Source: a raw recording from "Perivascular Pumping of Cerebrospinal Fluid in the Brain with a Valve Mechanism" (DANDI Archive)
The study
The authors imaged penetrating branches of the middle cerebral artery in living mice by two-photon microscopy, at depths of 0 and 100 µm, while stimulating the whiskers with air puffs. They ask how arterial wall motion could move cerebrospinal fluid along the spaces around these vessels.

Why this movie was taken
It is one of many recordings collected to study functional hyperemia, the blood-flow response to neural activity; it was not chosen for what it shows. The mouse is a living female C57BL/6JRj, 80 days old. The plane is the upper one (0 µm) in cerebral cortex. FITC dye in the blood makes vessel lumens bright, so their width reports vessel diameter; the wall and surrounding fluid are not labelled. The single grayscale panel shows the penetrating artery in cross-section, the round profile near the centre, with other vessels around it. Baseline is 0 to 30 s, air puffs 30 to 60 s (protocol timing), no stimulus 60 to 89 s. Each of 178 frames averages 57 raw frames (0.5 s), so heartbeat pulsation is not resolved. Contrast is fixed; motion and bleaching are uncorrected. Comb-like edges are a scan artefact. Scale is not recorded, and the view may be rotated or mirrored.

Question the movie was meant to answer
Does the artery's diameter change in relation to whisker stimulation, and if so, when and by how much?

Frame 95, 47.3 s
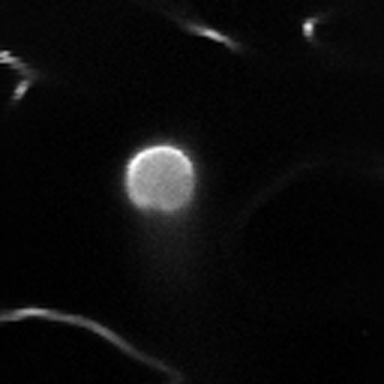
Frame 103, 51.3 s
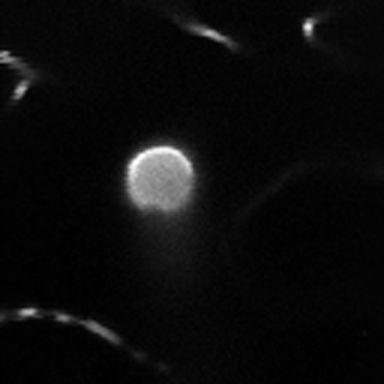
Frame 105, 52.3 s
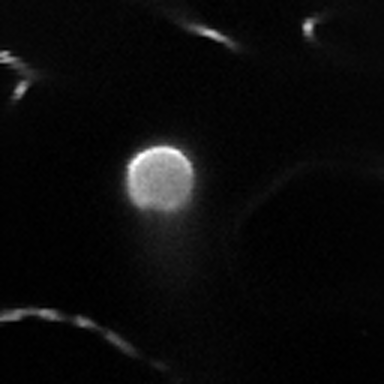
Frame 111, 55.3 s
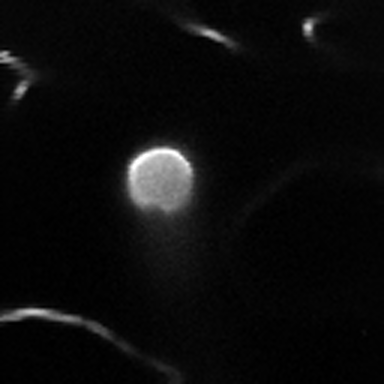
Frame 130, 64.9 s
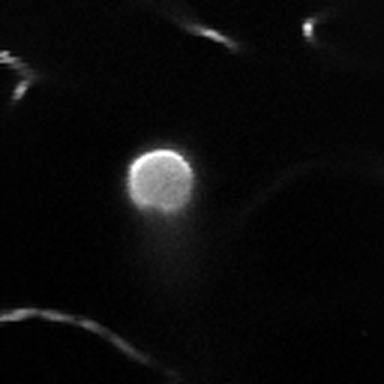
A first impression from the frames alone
One train of blood cells shuttles back and forth with almost no net flow. Seen: the plasma column breaks into short segments that keep their order and spacing. They slip back toward the bend (49.8-51.3 s), advance (to about 54.8 s), stand almost still (56.3-58.9 s), lie farther back by 59.9 s and return by 61.4 s. Known: capillary stalls, often caused by leukocytes, occur in mouse cortex, but a plain stall would hold cells in place. Inference: the pressures at the two ends of this branch nearly balance and repeatedly swap sign, as in a bridging capillary between two feeding or draining paths, or an intermittent plug sits downstream. The artery narrows smoothly for most of this period, so its diameter does not explain the reversals. At 0.5 s per frame, cells that jump a whole gap spacing between frames could mimic a reversal, but the small steps with preserved spacing make that less likely.

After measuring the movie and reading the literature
Red cells shuttle to and fro in a capillary
In one thin vessel of one mouse brain, a recognisable row of blood cells reversed direction four times in about 16 seconds, and then backed out of view, leaving the vessel apparently free of cells.

The decisive test, a kymograph at the raw 113 Hz, could not be run, and neither end of the vessel is in view. So what follows establishes motion, not its cause.

Blood cells exclude the plasma dye and appear as dark gaps in a bright column. I straightened the thin vessel and plotted it against time. Two runs of cells, at about 6-18 s and 39-68 s, interrupt a uniform column that looks free of cells.

In the second run, cells first pass too fast to resolve, then slow at frame 98-99. Four gaps have unequal spacings, a fingerprint traceable from frame 98 to 130. A template from frames 99-110 alone finds this train at r 0.94-0.97 in 14 of 20 later frames, with alternatives at most 0.69. The 6 other frames are weaker (0.78-0.92). The earlier, different train reaches 0.86 against the same template, so those weaker frames are not independent proof.

The train slips back, advances, stands nearly still for about 3 s, slips back 43 px, returns, and retreats: four reversals. Over frames 99-130 it travels 336 px for net +4 px, but net is +82 at frame 128 and about -42 at 132. It then moves left out of view and an apparently cell-free column remains. The first reader missed this exit. The earlier train appears to shuttle too, less securely.

Averaging is an unlikely source: the 0.5 s averages are contiguous, and gap contrast falls with speed (r = -0.65). Drift is under 0.7 px. Against independence from the artery, train position correlates with diameter at -0.73, and the first train leaves as the artery dilates. But steps correlate at -0.01, and the second exit precedes the next dilation.

The same vessel in recording 7 suggests opposite directions in different bursts, without tracked shuttling. The other four movies show other vessels or planes and cannot test it.

Nearly balanced end pressures are my preferred cause, at 60%; an unseen intermittent plug that redirects flow remains possible at 25%. Neither was tested. Cell type is inferred from the dark gaps, and plasma motion is invisible.

The nearest source I opened is a review crediting Kleinfeld and colleagues in 1998 with irregular flow, stalls and occasional reversal in single capillaries; the original was not available. Theory allows flow either way in a bridging vessel. The record does not mention this, and the source paper was not found. What remains is one clear example, in one vessel of one mouse, of a known behaviour.

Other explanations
1. Intermittent plug (leukocyte, or a narrowing) out of view, redirecting flow: about 25%, untested. For: near standstill in frames 113-118; stalls are known. Against: a plug alone stops cells but does not carry them back 40-80 px; no distinct blocking cell in view.
2. Artery diameter driving the shuttling: about 5%. For: T1 position and diameter correlate at -0.73 over frames 99-130, and the first train leaves at 17.6-18.1 s as the artery begins to dilate (about 17.5 s). Against: frame-to-frame steps correlate at -0.01; the second exit (64.9-67.5 s) precedes the 70.5 s dilation. The -0.73 may be two slow trends; 1 of 2 exits coincides.
3. Averaging or aliasing of one-way flow: about 3%. Frames are contiguous averages, so there is no sampling dead time, and cells crossing a gap spacing within 0.5 s would blur. Not fully excluded without raw data, especially for blurred frames 119, 122, 129.
4. Drift or focus: under 1%; drift under 0.7 px against tens of px.
5. Something else, for example changes in neighbouring branches or breathing or body movement: about 6%, untested.

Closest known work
Nearest that I opened: PMC13334891 (review). Its table credits Kleinfeld et al. 1998 (rat, 128 s recordings) with 'Irregular RBC flow including stalling and occasional direction reversal'. Same: stalls and reversals of red cells in single cortical capillaries. Left as new: one mouse example in which an identified train is followed through four reversals and a backward exit. The original (PMC28114) was not available, so it may already show this.
PMC9270315 (opened): theory that a redundant bridging vessel can carry flow either way and oscillate; a possible mechanism, not tested here.
PMC6750893 (opened): red cells cause fluctuating flow at capillary bifurcations; no reversal passage found.
PMC10495839, PMC12340613, PMC5347440: opened for keyword passages, no capillary reversal passage found.
PMC6501506: not available.

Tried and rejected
First centreline left the vessel and was replaced. Arterial driving: 1 of 2 exits coincides with dilation onset, steps uncorrelated. Aliasing by one gap spacing: disfavoured by unequal spacings in 14 of 20 held-out frames. Template failed beyond frame 130 (r 0.37-0.75 in 131-135), so only pair shifts are used there. Automated vessel statistics in other movies were too crude for direction.
Corrected since the first draft: best-alternative range is 0.57-0.69, and the net displacement is stated to depend on the end frame.

